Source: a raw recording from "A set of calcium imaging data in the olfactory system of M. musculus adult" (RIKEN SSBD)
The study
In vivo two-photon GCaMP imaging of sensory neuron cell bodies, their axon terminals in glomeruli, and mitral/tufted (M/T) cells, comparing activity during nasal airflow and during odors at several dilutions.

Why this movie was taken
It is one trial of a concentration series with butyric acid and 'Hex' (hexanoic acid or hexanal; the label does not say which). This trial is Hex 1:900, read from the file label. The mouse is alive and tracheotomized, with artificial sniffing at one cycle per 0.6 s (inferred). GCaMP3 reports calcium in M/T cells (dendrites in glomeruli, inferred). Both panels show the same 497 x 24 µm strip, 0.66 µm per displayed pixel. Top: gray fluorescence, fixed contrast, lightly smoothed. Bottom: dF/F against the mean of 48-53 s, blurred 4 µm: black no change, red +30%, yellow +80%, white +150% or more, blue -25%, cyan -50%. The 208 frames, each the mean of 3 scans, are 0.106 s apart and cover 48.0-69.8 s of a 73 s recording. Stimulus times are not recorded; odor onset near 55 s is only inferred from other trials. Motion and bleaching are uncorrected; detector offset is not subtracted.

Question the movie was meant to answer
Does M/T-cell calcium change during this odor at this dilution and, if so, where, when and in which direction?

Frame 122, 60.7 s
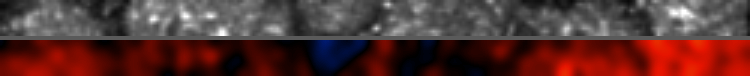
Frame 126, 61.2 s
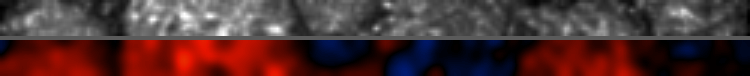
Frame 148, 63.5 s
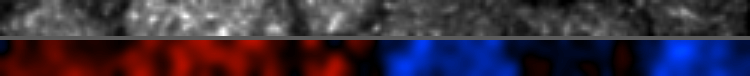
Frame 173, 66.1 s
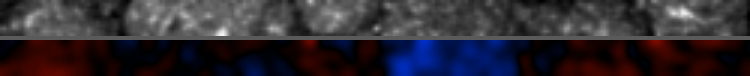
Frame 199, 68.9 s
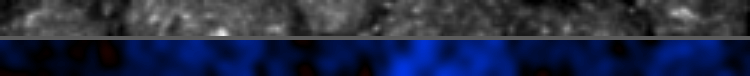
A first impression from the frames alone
Two kinds of post-odor suppression: one lowers the level, the other also shrinks the sniff response. Seen: after about 61.5 s both glomeruli fall below rest. The right end still swings by about 17 percentage points per sniff (from about -17% to its mean), close to its swing before odor, and recovers within a few seconds. The glomerulus just right of mid-strip stays about 9-17% low with swings less than half as large, and is only partly recovered by 69.8 s, although it was excited up to about 58 s. Inference: the first resembles a subtractive shift, such as reduced tonic input or after-hyperpolarization. The second resembles reduced gain, such as adapted sensory axons or presynaptic inhibition. The notes treat them mainly as differences in duration.

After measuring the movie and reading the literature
Post-odor dips weaken sniff responses by different amounts
After the odor, two patches of smell-processing nerve fibers dim and respond less to each sniff, one slightly and the other strongly, which looks more like two degrees of dampening than two separate mechanisms, although the test is not decisive.

Tests that would decide the cause (axon-terminal imaging, GABA-B block, known detector offset, repeats at one dilution) were not available. What follows is seen in two glomeruli of one mouse.

Before odor, both glomeruli brighten and dim with each artificial sniff, about every 0.6 s. After Hex, both fall below rest in 3 of 3 trials. The first reader proposed two kinds of suppression: a lowered level with intact sniff responses at the right end (R), and reduced gain just right of mid-strip (M).

The difference in size is real. In the first seconds after odor R keeps 0.81, 0.88 and 0.86 of its swing at 1:100, 1:900 and 1:2700, while M keeps 0.72, 0.41 and 0.51; M's ratio is lower in 17 of 18 cycles. M is still low when the clip ends. Drift, saturation, repeated frames and frame averaging do not explain it.

The difference in kind is doubtful. R's swing also falls, by 12-19%, in 3 of 3 trials, though model-free peak-to-trough is borderline in this movie (p = 0.056). Butyric acid silences R and reveals its flat floor; above that floor R keeps 0.77-0.82 of its level after Hex. Swing thus falls nearly, but not quite, in proportion to level. M's weak swings are not peculiar to the after-odor state: they also occur while butyric acid inhibits M, in 2 of 2 trials (0.46 and 0.35).

Several results speak against a simple unified account. Within post-odor cycles alone R's slope of swing on level does not exclude zero (0.69, CI -0.10 to 1.54), so some additive shift may be present. R and M do not share a line even after subtracting gap brightness, so the reader's own refutation test was not met. M's slope is shallower with Hex than under butyric acid (2.18 v 2.83). Swing does not follow level everywhere: M's swing rises little during Hex excitation, and R's swing collapses at butyric acid onset while its level is high.

My reading is graded scaling of sniff-driven activity, stronger in M (about 65%). GCaMP3 nonlinearity or unequal background may produce part or all of the steeper slope in M.

The probable source paper, Iwata and colleagues 2017 (inferred), was not available, so whether Fig 6/S6 plots this is unknown. Open work already treats glomerular signals as sums of sniff transients with changing amplitude and reports off and suppressed responses. Interest is low.

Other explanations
1. R mainly subtractive, M gain loss (first reader). For: R loses only 12-19% of swing, R's post-only slope includes zero, M loses more in 3 of 3 trials and the glomeruli do not share a line. Against: R's swing still falls in 3 of 3, pre + post slope above zero in 3 of 3, and M behaves alike during Bua inhibition. About 20%.

2. Indicator nonlinearity or threshold. GCaMP3 is supralinear at low calcium (established knowledge), so a subtractive change in calcium would shrink swings at low level. Not tested here. About 40% as an important contributor; compatible with the main explanation or rival 1.

3. Different static background (neuropil, out-of-focus light, detector offset) makes M's slope steeper. Offset leaves swing ratios unchanged but not levels. Subtracting gap brightness does not merge the slopes; M's true floor was never recorded. About 35% as the cause of the slope difference.

4. Adapted sensory axons versus lateral or presynaptic inhibition. M excited by Hex then depressed suits adaptation; M depressed during Bua shows inhibition-like suppression gives a similar signature. Undecidable here.

5. Motion, bleaching or frame averaging. Small drift, and neighbours move in opposite directions in the same frames. Averaging 3 scans attenuates swings by a nearly fixed factor because the sniff period is stable. Below 3%.

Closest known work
Nearest opened: PMC3610170 (passages read): glomerular M/T fluorescence modelled as summed sniff transients whose amplitude habituates during odor. Same: mean level built from sniff transients, so level and swing should change together. Differs: odor period, not suppression below rest. Left as new: only the size and duration of the post-Hex swing loss in two glomeruli.

PMC8474650 (passages read): two-photon M/T glomeruli; of 500 output measurements, 28 on and off responses, 2 off responses, 2 off increase followed by suppression, 9 suppressed by odor. Same: off and suppressed responses. Differs: no sniff-swing versus level test in the passages read.

PMC7378796 (passages read): sniff-locked baseline calcium in M/T cells. Differs: no post-odor gain in the passages read.

PMC4672005 (passages read): odor adaptation of M/T spiking. Differs: no post-odor sniff swing in the passages read.

PMC8369031 (review, passages read): divisive normalization and sensitivity shifts in the bulb. Differs: no such measurement in the passages read.

PMC3761593 (odor afterimage; title seen in a check, not openable): closest by title; content unread.

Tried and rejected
Withdrawn: the waveform-regression gains of a check (R 0.70-0.77, M 0.33-0.58) used interpolated six-bin averages, which smooth the post-odor wave and bias gain downward; multi-cycle fits in a check replace them. The fixed points from that regression (R -0.46/-0.70/-0.46 against a floor of about -0.64) are not used either, and two of three disagreed with that floor.

First fits with a 0.63 s period were replaced by 0.597 s. A single line for both glomeruli was rejected. Extra loss in post-Hex M beyond its level was rejected (residual +0.11). M's sniff peak lags R by about 100 ms during odor and 31-50 ms just after, against -5 to -7 ms before; comparison with other glomeruli was inconsistent, so left aside. Searches for a paper on post-odor sniff-swing loss found none.

